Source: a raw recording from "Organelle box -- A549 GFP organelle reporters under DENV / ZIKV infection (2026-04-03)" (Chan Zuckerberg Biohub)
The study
Live A549 human lung adenocarcinoma cells, each well carrying one GFP-tagged organelle marker, were imaged in 3D every 6 h on a spinning-disk confocal in two uninfected wells, a dengue-virus well and a Zika-virus well.

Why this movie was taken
It is one of 9 fields from the Zika well (D1) with the LAMP1 marker; 8 dengue and 18 uninfected fields share its layout and fixed contrast for comparison. Fields of one well may overlap and are not independent replicates. Left: GFP-tagged LAMP1, a lysosome marker, as a maximum projection that may not span the whole cell depth (reduced in size, gamma 0.7, brightest parts can saturate). Right: label-free phase, one plane, reconstructed from brightfield. Scale 0.352 µm per pixel. Only 4 frames, at 0, 6, 12 and 18 h after the first; filming began a few hours after virus was added, exact delay and dose not given. No channel shows which cells are infected. Cells can move, divide or detach unseen between frames. Bleaching, drift and focus are not corrected. The field was not chosen for what it shows and may be uneventful.

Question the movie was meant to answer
What, if anything, changes in the LAMP1 signal and in the cells' number, shape and texture over 18 h in a Zika-virus well?

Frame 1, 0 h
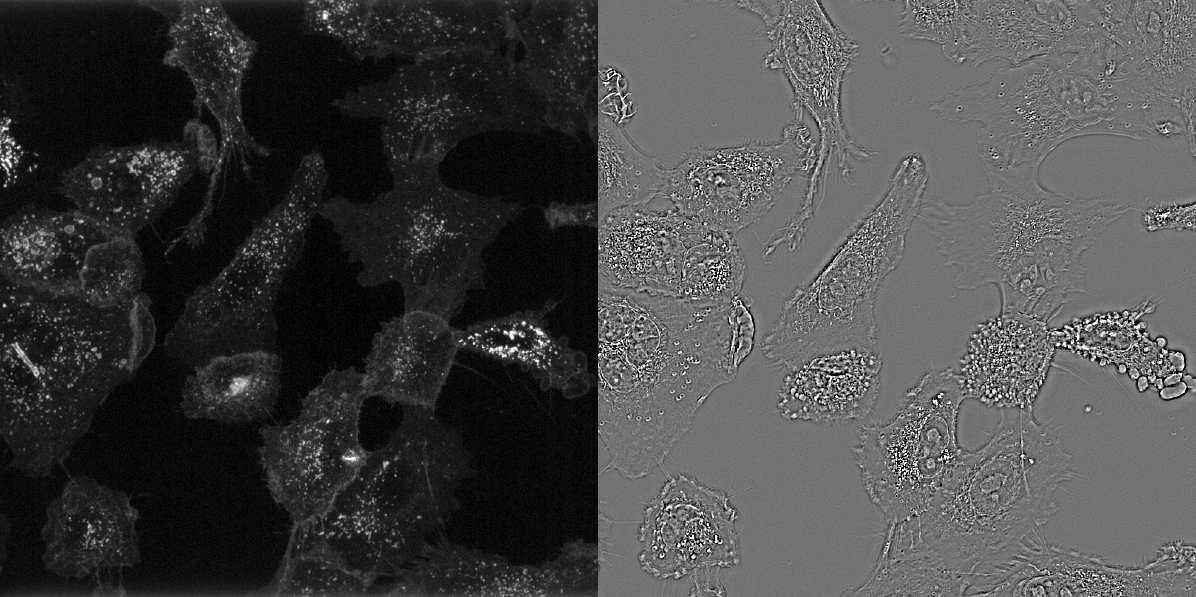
A549 cells, a line from human lung adenocarcinoma, run their degradation system through lysosomes and late endosomes, acidic compartments that motors carry along microtubules between the nucleus and the periphery. LAMP1 is a heavily glycosylated protein of their limiting membrane, so the GFP tag reports where these compartments are and how much tagged protein they hold, but not their acidity or activity. In other work, Zika virus enters by endocytosis, fuses from acidified endosomes and then replicates on remodelled ER. The experiment asks whether infection also shifts lysosomes and damages the cells.

Here most cells are still well spread and attached, with thin lamellae, retraction fibres and clear nuclei in phase, and cover about two thirds of the field. Their lysosomes are small separate puncta, often gathered beside the nucleus with others scattered outward. Fainter LAMP1 outlines the cell edges, as expected if some of it reaches the plasma membrane, perhaps more so when overexpressed.

The population is already uneven. Several cells are compact and granular; one of them, near the centre, holds a dense LAMP1 mass about 9 µm long in place of scattered puncta. A narrow cell packs large, intense LAMP1 bodies around a dark, probably nuclear, area while its far end blebs, suggesting stress or early death. Nothing shows whether either is infected; natural variation and sporadic death in culture are equally possible this early.

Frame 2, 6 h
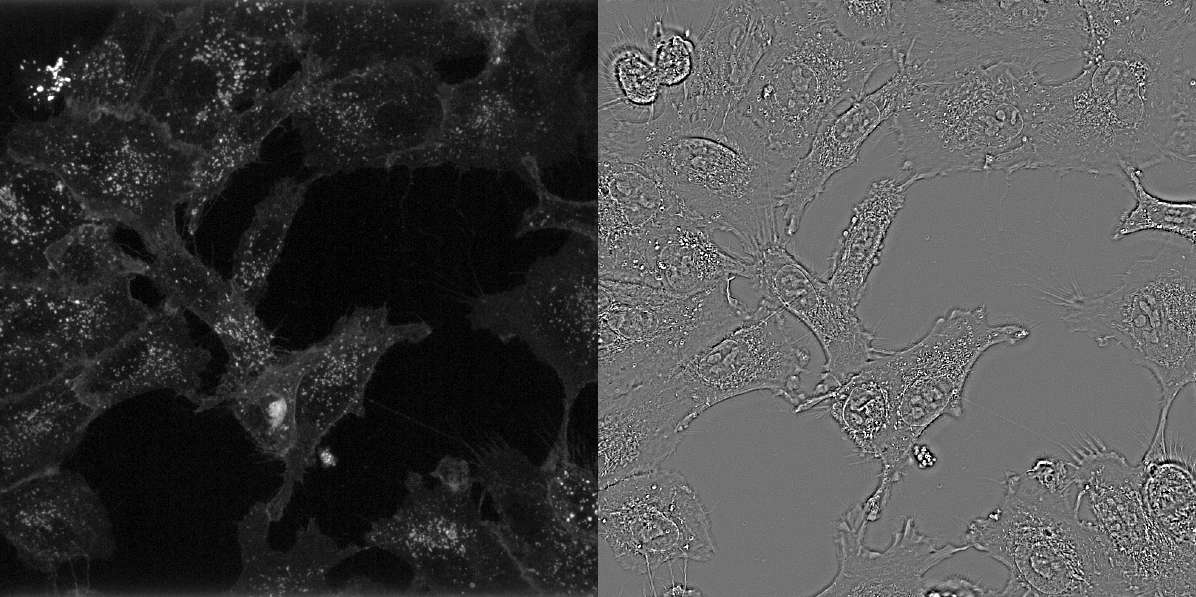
The cells have stayed motile and adherent, and the layer has reorganised rather than collapsed. Spread cells now crowd the left and upper parts of the field, stretching thin processes and long fibres across the gaps, and cover has risen from about 64 to 72%. With six hours between frames, few individuals can be followed, but one probably can: the central cell with the dense LAMP1 mass has flattened and shows a nuclear outline. Its compact, granular state was therefore probably transient, perhaps incomplete spreading, rather than progressive viral damage.

That mass is still about 10 µm long and lies beside the dark area, probably its indented nucleus, so packed juxtanuclear lysosomes are a simple reading; engulfed material remains possible. Lysosomes in most other cells remain small, separate puncta, so LAMP1 shows no general swelling or collapse into clusters.

The cells are also dividing. At the upper left, two rounded lobes joined across a deep cleft and anchored by radial retraction fibres look like a cell in cytokinesis, with intense LAMP1 bodies gathered at the cleft and in one lobe. A rounded cell at the lower right edge, with similar fibres and enlarged puncta, could be in mitosis, though loss of adhesion can also round a cell.

The blebbing narrow cell is gone from its place, having died, detached or moved. Near the central cells lies a small LAMP1-rich cluster of spherules, about 70 µm from where that cell stood, so it is not obviously its remnant. A LAMP1-rich granular patch sat at a cell edge only about 9 µm away at 0 h and may be its source.

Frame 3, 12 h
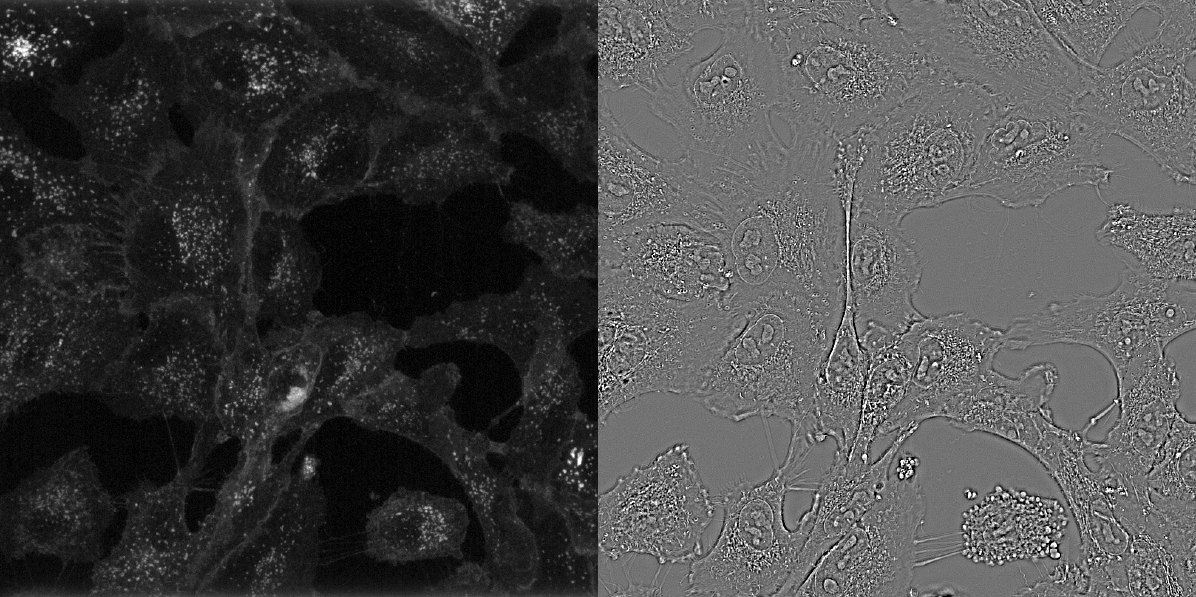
The cells keep migrating and spreading, so the layer is still closing its gaps rather than breaking down; cover has reached about 84%. Elongated cells now bridge the space between the central group and the lower right, and a spindle-shaped cell stretches a long thin process, with LAMP1 along it, upward between its neighbours.

The most altered cell, at the lower right, has contracted, covered itself in small, fairly even spherical blebs and left retraction fibres anchored to the substrate. Strong actomyosin contraction with weakened adhesion would produce this, in a living cell or one entering apoptosis. Its LAMP1 stays as separate puncta, mostly on one side, and it has not broken into fragments, so death is not shown. Its infection status is unknown.

Elsewhere lysosomes stay small, separate and mostly juxtanuclear. Puncta are on median roughly a tenth dimmer than at 0 h, but uninfected fields also dim by several percent, so bleaching, focus or thinner cells are likelier than a viral effect. The large LAMP1 mass persists, little changed in size, against the nucleus of what is probably the same central cell, so it is a stable structure.

The joined lobes at the upper left are gone, and a spread cell there carries a similarly LAMP1-rich cluster, as expected if a daughter has flattened after division. At the right edge, a spread cell with large LAMP1 bodies now lies where the rounded cell was, so that cell probably re-spread too.

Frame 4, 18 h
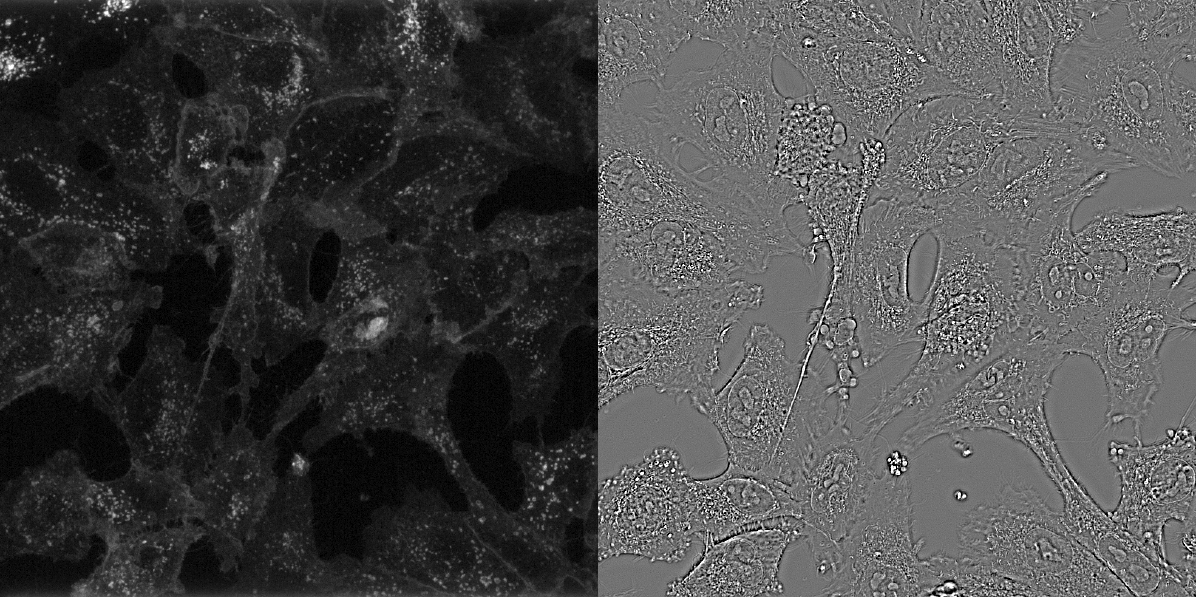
The cells have nearly filled the central gap by migrating and spreading, and cover about 88% of the field, so the layer still shows no general cytopathic collapse. The spindle-shaped cell appears to have moved its body up along its former thin process, and a new process now trails behind it; individual identity is uncertain after six hours.

Compact, blebbing states have become more frequent again. Beside the spindle cell's upper end, a granular cell carries large rounded bulges. LAMP1 outlines these and the cell edge while a cluster of puncta remains inside, so the bulges are probably blebs of the plasma membrane rather than internal vacuoles. Similar thinly outlined vesicles line a strand below, and cells at the lower left and lower right have small blebs along their margins. Early death, contraction and weakened adhesion are all plausible. The ER-derived vacuoles described for Zika in other work (PMC6971992) fit these surface bulges less well. The lower-right blebbing cell is gone and a flat cell occupies its place, so it may have re-spread, unless it detached and a neighbour moved in.

The large LAMP1 mass has probably travelled nearly 40 µm with its cell, which is coarsely granular again; the mass still flanks a narrow dark area, probably its nucleus. Two LAMP1-bright clusters now lie near the upper left, possibly the two daughters of the earlier division. Elsewhere lysosomes stay small and separate. Uninfected fields also contain granular or blebbing cells by this time, so without infection labels none of this can be assigned to Zika.

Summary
A549 cells sort endocytosed and worn-out material into late endosomes and lysosomes, which LAMP1 outlines. Motors on microtubules set how far these compartments spread from the nucleus, and the same cells crawl, adhere, divide and respread as the layer fills.

At 0 h the cells lay apart, most well spread with small, separate lysosomes. Several were compact and granular, one of them with a dense LAMP1 mass, and one narrow cell blebbed around large LAMP1 bodies. By 6 h the narrow cell was gone from its place, the mass-bearing cell had flattened, and a LAMP1-rich cell was probably in cytokinesis at the upper left. At 12 h elongated cells bridged the gaps, while a lower-right cell contracted and blebbed on retraction fibres. By 18 h cells had closed most of the central gap, and a flat cell lay where the blebbing one had been. A granular cell with large blebs now stood near the upper centre, and others had blebbing margins.

Damage stayed local, and most cells kept dispersed or juxtanuclear lysosomes throughout.

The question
The movie answers this partly. LAMP1 shows no obvious field-wide swelling, clustering or loss between 0 and 18 h. The median punctum dims by about 10%, but three uninfected fields dim by 5 to 10%, so this is not specific to Zika. Cell cover rises from about 64 to 88%, against 68–73 to 83–98% in those uninfected fields. Nuclei rise from roughly 20 to 30 by eye, by division and perhaps migration. Coarsely granular or blebbing cells are present at 0 h, scarce at 6 h and again present at 12 and 18 h; the uninfected fields also contain some.

Whether Zika causes any of this is not answered: infected cells are unmarked, and a few fields cannot separate one well from another. Collapse may simply not be due yet. In another study at one infectious unit per cell, infected A549 layers began to weaken near 24 h after infection and detached by about 60 h (PMC9431523).

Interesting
1. A dense LAMP1 mass, 9–10 µm long, persists from 0 to 18 h, probably in one moving cell and beside its nucleus. Persistence is fairly sure, identity is not: packed lysosomes fit best, and an engulfed corpse or internalised cell is possible. Zika replication sites cluster on one side of the nucleus in most infected A549 cells by 24 h (PMC13288479), but this mass is present too early and in one cell only, so that link is weak. Frequent 3D imaging with membrane, DNA, acidity and double-stranded RNA markers would distinguish these.

2. The granular cell at 18 h has large rounded bulges outlined by LAMP1, with a punctum cluster inside. These are probably surface blebs, from early death or from contraction, rather than Zika's ER vacuoles; confidence is moderate. The mass-bearing cell was granular at 0 h, spread at 6 h and granular again at 18 h, so such a state can reverse. An ER marker, viral protein staining, annexin V and a caspase reporter, compared with uninfected wells, would test it.

3. A small LAMP1-rich cluster of spherules stays near the same place from 6 to 18 h, moving under 10 µm per interval. A granular patch at a cell edge nearby at 0 h may be its source, so a living cell could have shed it; a dead remnant is also possible. I am moderately sure it is the same body. Viability dye, pH-sensitive labelling and faster imaging would show whether it is dead and later engulfed.

